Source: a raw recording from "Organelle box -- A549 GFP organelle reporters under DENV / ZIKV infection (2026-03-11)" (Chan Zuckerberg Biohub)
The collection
Live A549 human lung adenocarcinoma cells, each well carrying one GFP-tagged organelle marker, were imaged in 3D every 6 h on a spinning-disk confocal in two uninfected wells, a Dengue-infected well and a Zika-infected well per marker. With this marker there are 17 uninfected, 9 Dengue and 9 Zika fields; fields of one well may overlap and are not independent replicates.

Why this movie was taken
It is one of the uninfected fields against which infected fields can be compared; nobody chose it for what it shows, and it may be uneventful. Left: GFP-tagged PNPLA2, a marker for lipid droplets, as a maximum projection that may not span the cells' whole depth (gamma 0.7, fixed contrast, brightest parts can saturate). Right: label-free phase, one plane, reconstructed from brightfield. No nuclear, membrane or infection channel is shown. 0.353 µm per pixel. Four frames, at 0, 6, 12 and 18 h after the first; cells can move, divide or detach unseen between them. No correction for bleaching, drift or focus.

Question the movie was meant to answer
In uninfected cells, what do the PNPLA2 signal and the cells' number, shape and position look like over 18 h, and does anything change?

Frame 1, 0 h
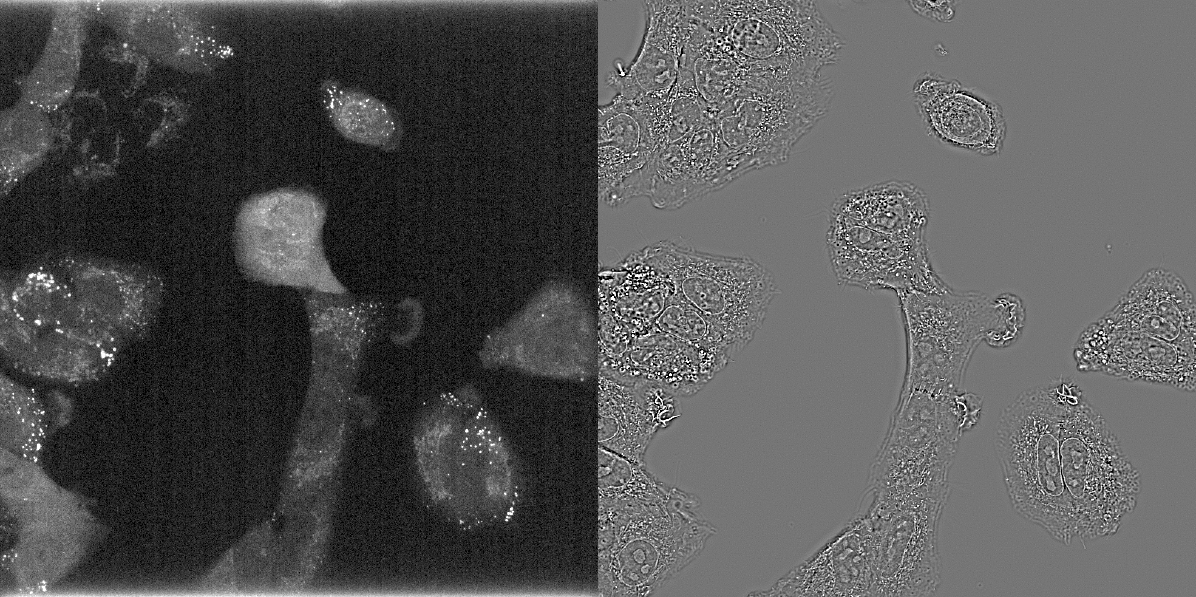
PNPLA2, also called ATGL, is the lipase that starts triglyceride breakdown. It clips one fatty acid from the neutral lipid stored in a droplet, and other work shows that its activity depends on the co-activator ABHD5 and is restrained by G0S2 (PMC3198459). Droplets buffer fatty acids between uptake, membrane synthesis and oxidation. Dengue virus is known to exploit them, through capsid binding (PMC2760139) and lipophagy (PMC3185800), so these uninfected A549 cells show how much the marker and the cells vary without virus.

The cells are spread in small epithelial islands with much open substrate, plus a strand of elongated cells and one small, compact, isolated cell. Outlined nuclei with nucleoli and broad, thin margins suggest most are healthy, and none is clearly in mitosis. Folded lobes on several free edges are probably membrane ruffles.

PNPLA2 differs sharply between neighbours. Some cells concentrate it in bright puncta, probably droplet surfaces, clustered around the cell body or near an edge. Several cells of the upper island show only a faint perinuclear mesh, so the amount of tagged protein probably varies too. The strand's cap, where phase shows at least two nuclei with a border between them, holds a strong diffuse pool with few puncta, consistent with lipase in cytosol or ER. Its cytoplasm is densely granular in phase, so little stored lipid cannot be inferred. Two nuclei lie side by side in one oval island, so it may be a recent daughter pair or a binucleate cell.

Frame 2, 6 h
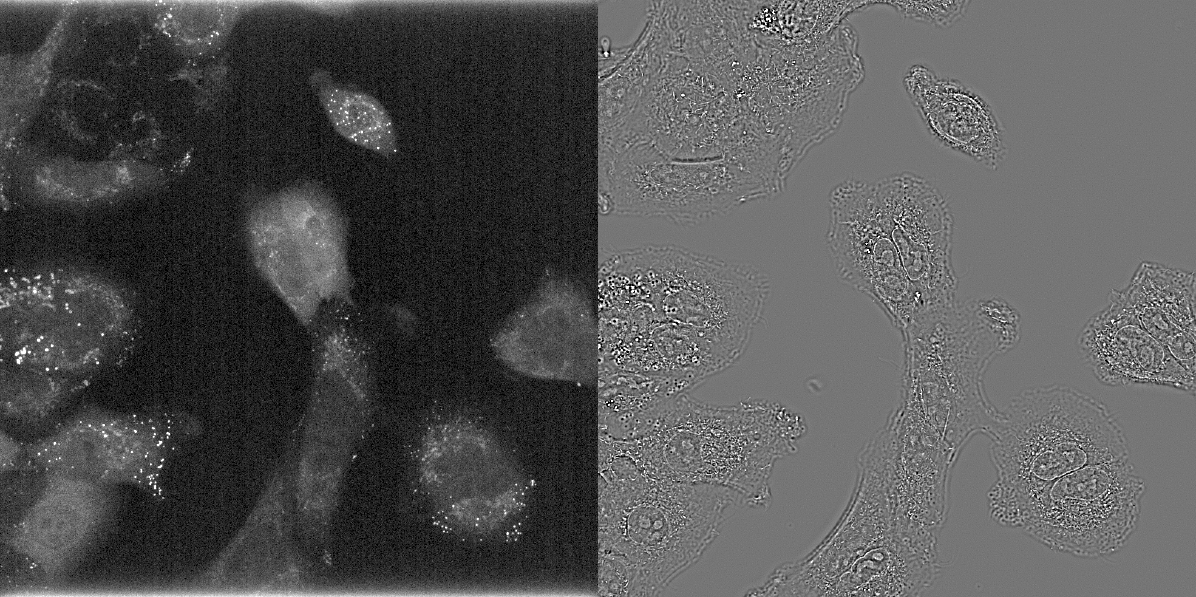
The cells are spreading and crawling while their PNPLA2 patterns largely persist, so the differences between neighbours outlast 6 h. Cell cover has risen from about 46% to 55% of the field as margins flatten. What appears to be the same punctate cell below the droplet-rich island has pushed its front roughly 45 µm into open substrate, and its nucleus about 30 µm, behind a ruffling tip, with PNPLA2 puncta still crowded toward its front. These are probably droplets carried along with the cytoplasm; nothing here shows that they fuel migration. A thin process now bridges the strand and the oval island, their first contact.

In the droplet-rich island, bright clusters have given way to more scattered puncta in about the same number, consistent with droplet transport or cell rearrangement more than lipolysis. The small isolated cell has become more spindle-shaped, its puncta now spread through the body rather than bunched at one end.

The strand's cap keeps its diffuse pool but is about a quarter dimmer per area. Its area grew by about a fifth and its summed signal fell only about a tenth, so spreading explains most of the dimming; the diffuse cell beside the punctate migrator did not dim, which argues against field-wide bleaching. The oval island still has paired nuclei, leaving daughters versus binucleate unresolved. No cell is clearly mitotic or dying.

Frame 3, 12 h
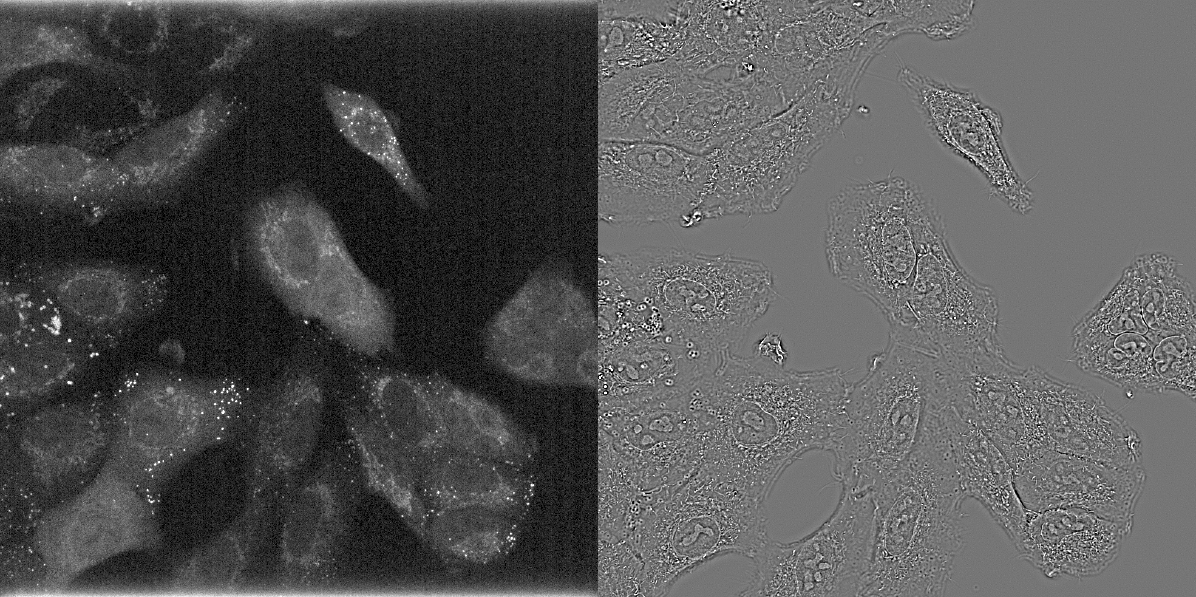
The islands are joining into a looser sheet that covers about two-thirds of the field. The punctate cell's leading side has met the strand, closing the open substrate between them around a remaining gap. This fits migration into free space followed by contact, though adhesion molecules are not labelled. The cell keeps bright PNPLA2 puncta at its margins, now in several separate groups, so its probable droplets moved within a maintained pool.

The former two-nucleus oval island now contains about five nucleated cell territories, some separated by clear borders, and its thin bridge to the strand has become a broad junction. Two cells dividing once each would give only four, so at least one neighbour, perhaps a strand cell that used the bridge, has probably joined, with unseen division supplying others. Puncta still line the outer edge.

The strand's cap has spread further, to about 1,600 µm² from 1,100 µm² at the start, with nearly unchanged summed marker, and its two cells now separate clearly. The upper one shows PNPLA2 in a perinuclear network, possibly ER, where other work finds ATGL before its delivery to droplets (PMC3138737); the lower stays diffuse. The isolated spindle cell has lengthened to nearly 60 µm and keeps its puncta. A small, folded, puncta-free body at the free edge beside the punctate cell resembles the ruffles seen there earlier, so it is more likely a ruffle or shed fragment than a dying cell.

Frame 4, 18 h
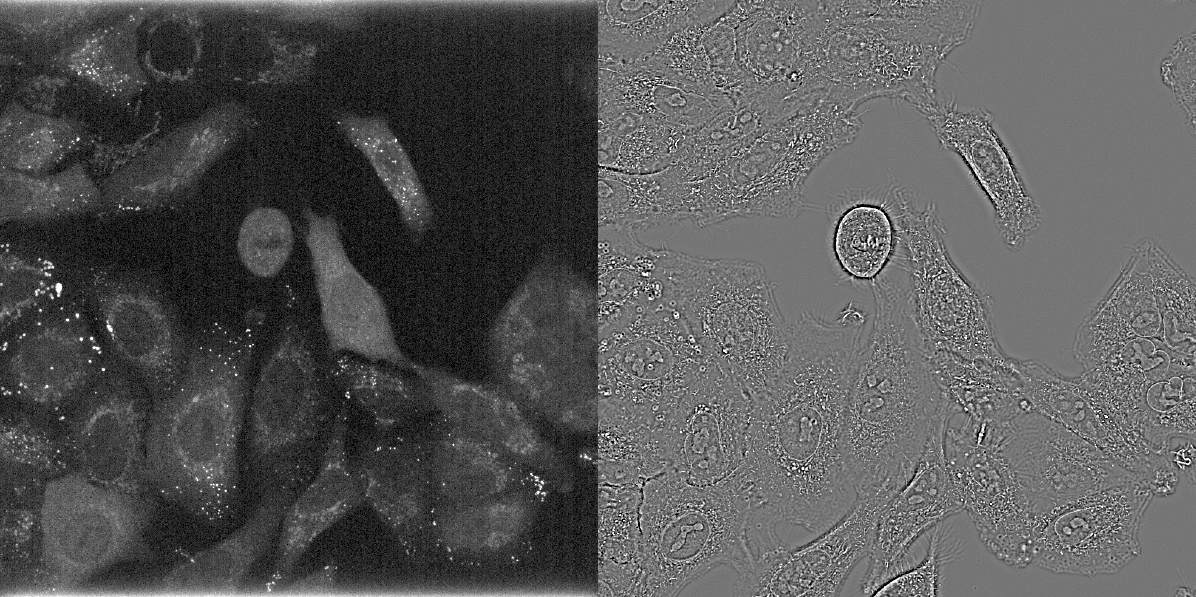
One cell has entered mitosis. Probably the upper cell of the strand's cap, it has rounded to about 20 × 25 µm, leaving fine retraction fibres on the substrate. A dark central bar in its PNPLA2 signal and matching structure in phase suggest chromosomes aligned near metaphase, although DNA is unlabelled. Its perinuclear PNPLA2 network is now nearly uniform, consistent with ER and cytoplasm reorganising at nuclear breakdown. This is the first clear sign of ongoing division here. A second cell, cut by the field's edge, has also pulled in and left retraction fibres, but its angular outline does not show whether it is rounding for mitosis or simply retracting.

The other cap cell stays diffuse but has narrowed and elongated. The sheet has largely filled the earlier gap and now reaches the right-hand island, so cells cover about 74% of the field, while the spindle cell touches the upper island by a thin bridge. The punctate cell has stretched, with probable droplets near both ends. The small folded body persists beside it, on the edge of its thin margin, which still fits a ruffle or fragment.

Over 18 h, then, cell shapes and contacts changed considerably, while punctate and diffuse PNPLA2 patterns mostly persisted without virus.

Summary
PNPLA2 (ATGL) starts triglyceride breakdown at lipid droplet surfaces, so its puncta probably mark droplets, while diffuse or reticular signal suggests a cytosolic or ER pool. At 0 h, the A549 cells form separate islands and a strand. Droplet-rich cells sit near others with almost no puncta, and a few carry little marker at all. By 6 h, the cells have spread and crawled; one punctate cell has advanced into open substrate with its puncta crowded toward the front, and a thin bridge links the strand to the oval island. By 12 h, that cell has met the strand, and the oval island has gone from two nuclei to about five nucleated territories, probably through both unseen division and joining neighbours. One cell of the strand's two-celled cap shows a perinuclear PNPLA2 network. By 18 h, the islands have largely joined into a sheet, the isolated cell has touched a neighbouring island, and a cap cell has rounded in probable metaphase with nearly uniform PNPLA2. The cells rearrange and apparently proliferate while differences in PNPLA2 pattern persist.

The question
The movie answers this partly. PNPLA2 stays heterogeneous in all four frames: the droplet-rich island at the field's edge keeps bright puncta, and the lower diffuse cell beside the punctate migrator stays diffuse. Puncta regroup, but their number holds near 240 through 12 h and is about 290 at 18 h. Cell cover rises steadily from 46% to 74%, so puncta and marker per cell area both end about a quarter lower. Three other uninfected fields show the same spreading and thinning of the signal, with a larger fall in puncta density, so neither trend alone would indicate infection. In the cap, dimming up to 12 h matches spreading, with summed signal nearly unchanged; elsewhere bleaching, focus and true loss cannot be separated. Cell number probably rises, supported by the oval island at 12 h and the mitotic cell at 18 h, but migration between islands and across the field edge prevents a firm count. One field cannot define the uninfected range.

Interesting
1. Neighbouring cells keep diffuse or punctate PNPLA2 for up to 18 h. This could reflect stable differences in stored lipid, ABHD5 or G0S2 binding, or tagged-protein expression. Excess lipase might also consume the droplets it would otherwise mark: ATGL overexpression shrinks droplets in HeLa cells (PMC3138737). Persistence is fairly certain; the cause is not. Neutral-lipid dye plus perilipin-2 staining, oleate loading, sorted clones and a catalytically dead tagged PNPLA2 would separate these.

2. Puncta often lie toward free edges, in the oval island at 6 to 18 h and the migrating cell at 6 h. Droplets may be carried outward along microtubules, or excluded from the crowded centre. The pattern is moderately certain, any role in migration speculative. Minute-scale imaging with nocodazole, and separately NG-497, which inhibits human ATGL where Atglistatin does not (PMC9011347), would test transport and function.

3. The cap cell's perinuclear PNPLA2 network at 12 h is nearly uniform in the probable mitotic cell at 18 h. PNPLA2 may follow ER reorganisation, though rounding and projection could blur it. Mitosis is likely, this cell's identity less so. DNA and ER markers imaged every few minutes would test this.

